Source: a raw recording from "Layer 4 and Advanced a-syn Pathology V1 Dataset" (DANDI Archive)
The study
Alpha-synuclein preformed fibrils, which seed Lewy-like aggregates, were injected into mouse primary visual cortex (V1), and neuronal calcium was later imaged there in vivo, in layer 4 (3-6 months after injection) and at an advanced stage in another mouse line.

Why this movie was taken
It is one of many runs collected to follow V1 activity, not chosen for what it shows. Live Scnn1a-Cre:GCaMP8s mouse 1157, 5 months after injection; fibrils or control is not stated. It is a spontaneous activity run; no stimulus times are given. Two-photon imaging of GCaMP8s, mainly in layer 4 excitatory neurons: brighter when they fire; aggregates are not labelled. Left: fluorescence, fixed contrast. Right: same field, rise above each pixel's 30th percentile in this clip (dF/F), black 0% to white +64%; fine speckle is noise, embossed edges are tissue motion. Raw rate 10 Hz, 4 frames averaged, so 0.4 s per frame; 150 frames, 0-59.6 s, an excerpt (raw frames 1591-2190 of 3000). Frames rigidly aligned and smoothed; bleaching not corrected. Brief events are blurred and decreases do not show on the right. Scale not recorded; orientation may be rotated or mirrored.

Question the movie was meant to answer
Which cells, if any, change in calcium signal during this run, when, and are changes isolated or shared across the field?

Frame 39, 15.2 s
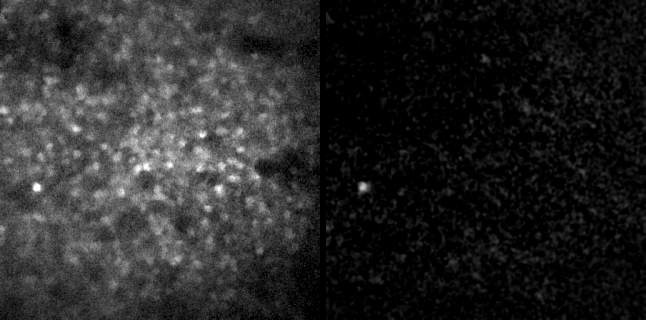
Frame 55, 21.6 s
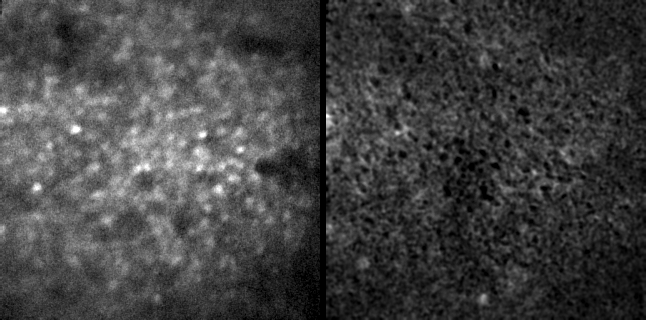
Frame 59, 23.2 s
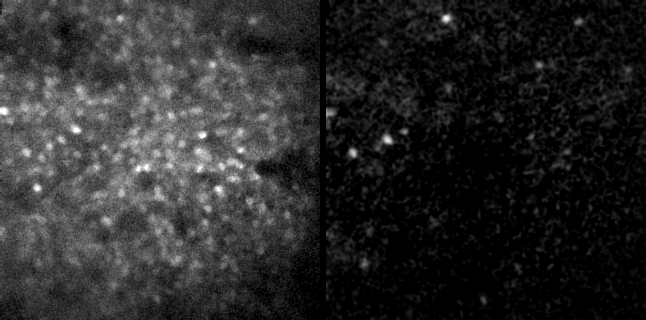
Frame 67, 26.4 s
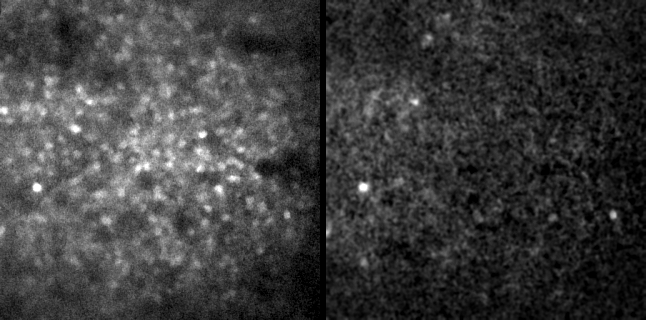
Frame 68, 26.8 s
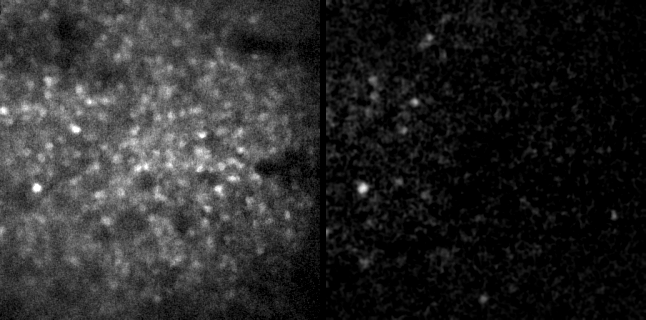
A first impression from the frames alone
Two adjacent neurons fire in largely complementary epochs: one when the network is quiet, the other during population bouts. Frames: the dominant soma is strong near 12-15, 18-20, 26-31, 44 and 57-60 s, mostly when few other cells are raised. At 36.0-38.0 s it is a dark pit in the lifted field, while its close neighbour is among the strongest cells at 37-39 s. The same neighbour is strong again at 47.6-48.4 s and still raised at 49.6 s, when the dominant soma is not clearly raised. Both are raised at 44.0 s, the neighbour weakly, so the exclusion is not absolute. Established: V1 neurons differ widely in how strongly they follow the local population. Inference: neighbouring layer 4 cells may receive different inputs, or inhibition recruited by the bout may silence the dominant cell. An excitability change from pathology is possible but untestable here, because treatment is unknown. Main alternative: a bright soma gains proportionally less dF/F from added haze, so the pit alone does not prove suppression.

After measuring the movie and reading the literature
Two nearby neurons: turn-taking not shown
In the resting mouse visual cortex, one steadily bright neuron is dim while a neighbour and many other cells light up, but this clear pattern occurs in only one of four group events, and one minute of video does not show that the two cells take turns.

What could not be tested comes first: the full run, behaviour, treatment and inhibition are all missing. This is one pair of cells in one minute with four population bouts, and none of five other movies contains the pair.

The first reader proposed that two adjacent layer 4 neurons alternate, a dominant cell (A) firing in quiet periods and its neighbour (B) in bouts. The listed epochs are real. A is low and B high in the strongest bout, 36-39 s. They lie about three soma diameters apart, with another cell closer to A.

The alternation is not supported. A is clearly low in one of four bouts, intermediate in one, and high in two (31-33 and 46.8-48.8 s). It is also low in three quiet epochs, and its correlation with the population is -0.10 (p=0.51). At moderate thresholds both cells are on in 19 of 150 frames, against 19.5 expected. Their correlation is -0.28 on the clipped core and -0.20 on A's rim (p=0.11 and 0.13), and -0.13 without 32.8-40 s. On the rim it goes from +0.24 to -0.20 as neuropil subtraction goes from none to full.

The dark pit is not suppression below floor. A's raw level there is 251, against 235 at 50-55 s and 194 at 0-1.6 s, while its percentile baseline is 263. Most of the fall had happened by 33.6-35.2 s, before B rose.

Several measurements go the other way. A falls by 11-15% from the preceding window in four of four bouts, when at most 3 of 27 bright static cells fell as much. At strict core thresholds overlap drops below chance (3 against 9.5 frames, p<0.01). Clipping caps the core in hazy frames, but the rim also leans below chance, never reaching 0.05 (lowest p=0.07). One rank correlation gave p=0.035. Weak opposition therefore remains possible; strict alternation does not.

The processing could have contributed. Display clipping affects A's core in 101 frames, the right panel hides decreases, four-frame averaging blurs onset order at the 0.4 s scale, bouts coincide with lost sharpness, and a 60 s excerpt holds only one large event. Processing cannot explain A's second-long plateaus, which exceed any neuropil change.

The simplest reading, inferred, is one population-following cell and one persistently active cell with independent slow levels. A continuum of population coupling among intermixed V1 pyramidal cells is known (PMC6557841), and locomotion affects them diversely (PMC5946730). Fibril models show raised activity elsewhere (PMC8643497), but no link can be drawn. The record holds no analysis and no source paper was found. Nothing new is established.

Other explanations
(1) Bout-recruited inhibition reduces A. For: the 4 of 4 modest drops. Against: neuropil coefficient and clipping matter, bouts have lower sharpness, the rim shows no drop at 37 s, and most of the large fall precedes that event. Untested: no inhibitory cells or membrane recording. About 10%.

(2) A follows a behavioural state opposed to the population's. For: slow levels; diverse pyramidal running correlations are known (PMC5946730). Against: low in three quiet epochs. Untested: no behaviour. About 10%.

(3) Haze, clipping, neuropil over-subtraction or axial motion creates the modest bout drops and negative correlation. For: the rim correlation changes sign with coefficient; sharpness falls. Against: static controls have median ratios of 1.00-1.03, and the most clipped static control (0.31, as A) falls in only 2 of 4 bouts (0.93, 1.15, 0.92, 1.05). It cannot make A's plateaus. About 13% as the main account of the opposition.

(4) Pathology: treatment unknown, untestable. About 2%.

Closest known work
Nearest opened: PMC6557841 (passages). Two-photon calcium imaging in mouse V1 layer 2/3: in spontaneous activity pyramidal cells range continuously from weakly coupled soloists to strongly coupled choristers, intermixed salt-and-pepper. Same: neighbours differ in coupling. Differs: layer 2/3, many cells; no complementary pair in the passages read. Left as new: nothing established, only one layer 4 example.

PMC5946730 (passages): locomotion has on average little effect on V1 pyramidal baseline activity, with diverse effects between cells; warns that uncorrected neuropil gives artifactual negative correlations. Differs: behaviour measured.

PMC8643497 (passages): striatal alpha-synuclein fibrils; raised spontaneous activity and whisking-related synchrony in layer 2/3 somatosensory cortex. Differs: area, layer, injection site, known groups.

PMC4449271: tried from memory as the original population-coupling paper, not in the collection; a lead only. PMC13171287: listing only, not opened; soloists and choristers in macaque V1/V4.

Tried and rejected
- Core traces alone: clipped, so checked on the rim (about 0.7% of rim pixels clipped on average).
- Right-panel dF/F alone: its 30th-percentile baseline lies inside A's active range and decreases show as black.
- Field mean as population rate: carries haze; replaced by dynamic ROIs without A and B.
- A single overlap threshold: replaced by 24 core and 16 rim combinations. Rim counts do not reach significance but lean the same way.
- Matching A and B in other movies: failed.
- Synthetic complementary partners: detected 100/100 at each of three noise levels. This shows sensitivity to strict, continuous complementarity only, not to weak or intermittent opposition.
- Near-pair counts in other movies come from smoothed, clipped video and automatic ROIs; a rough background only.

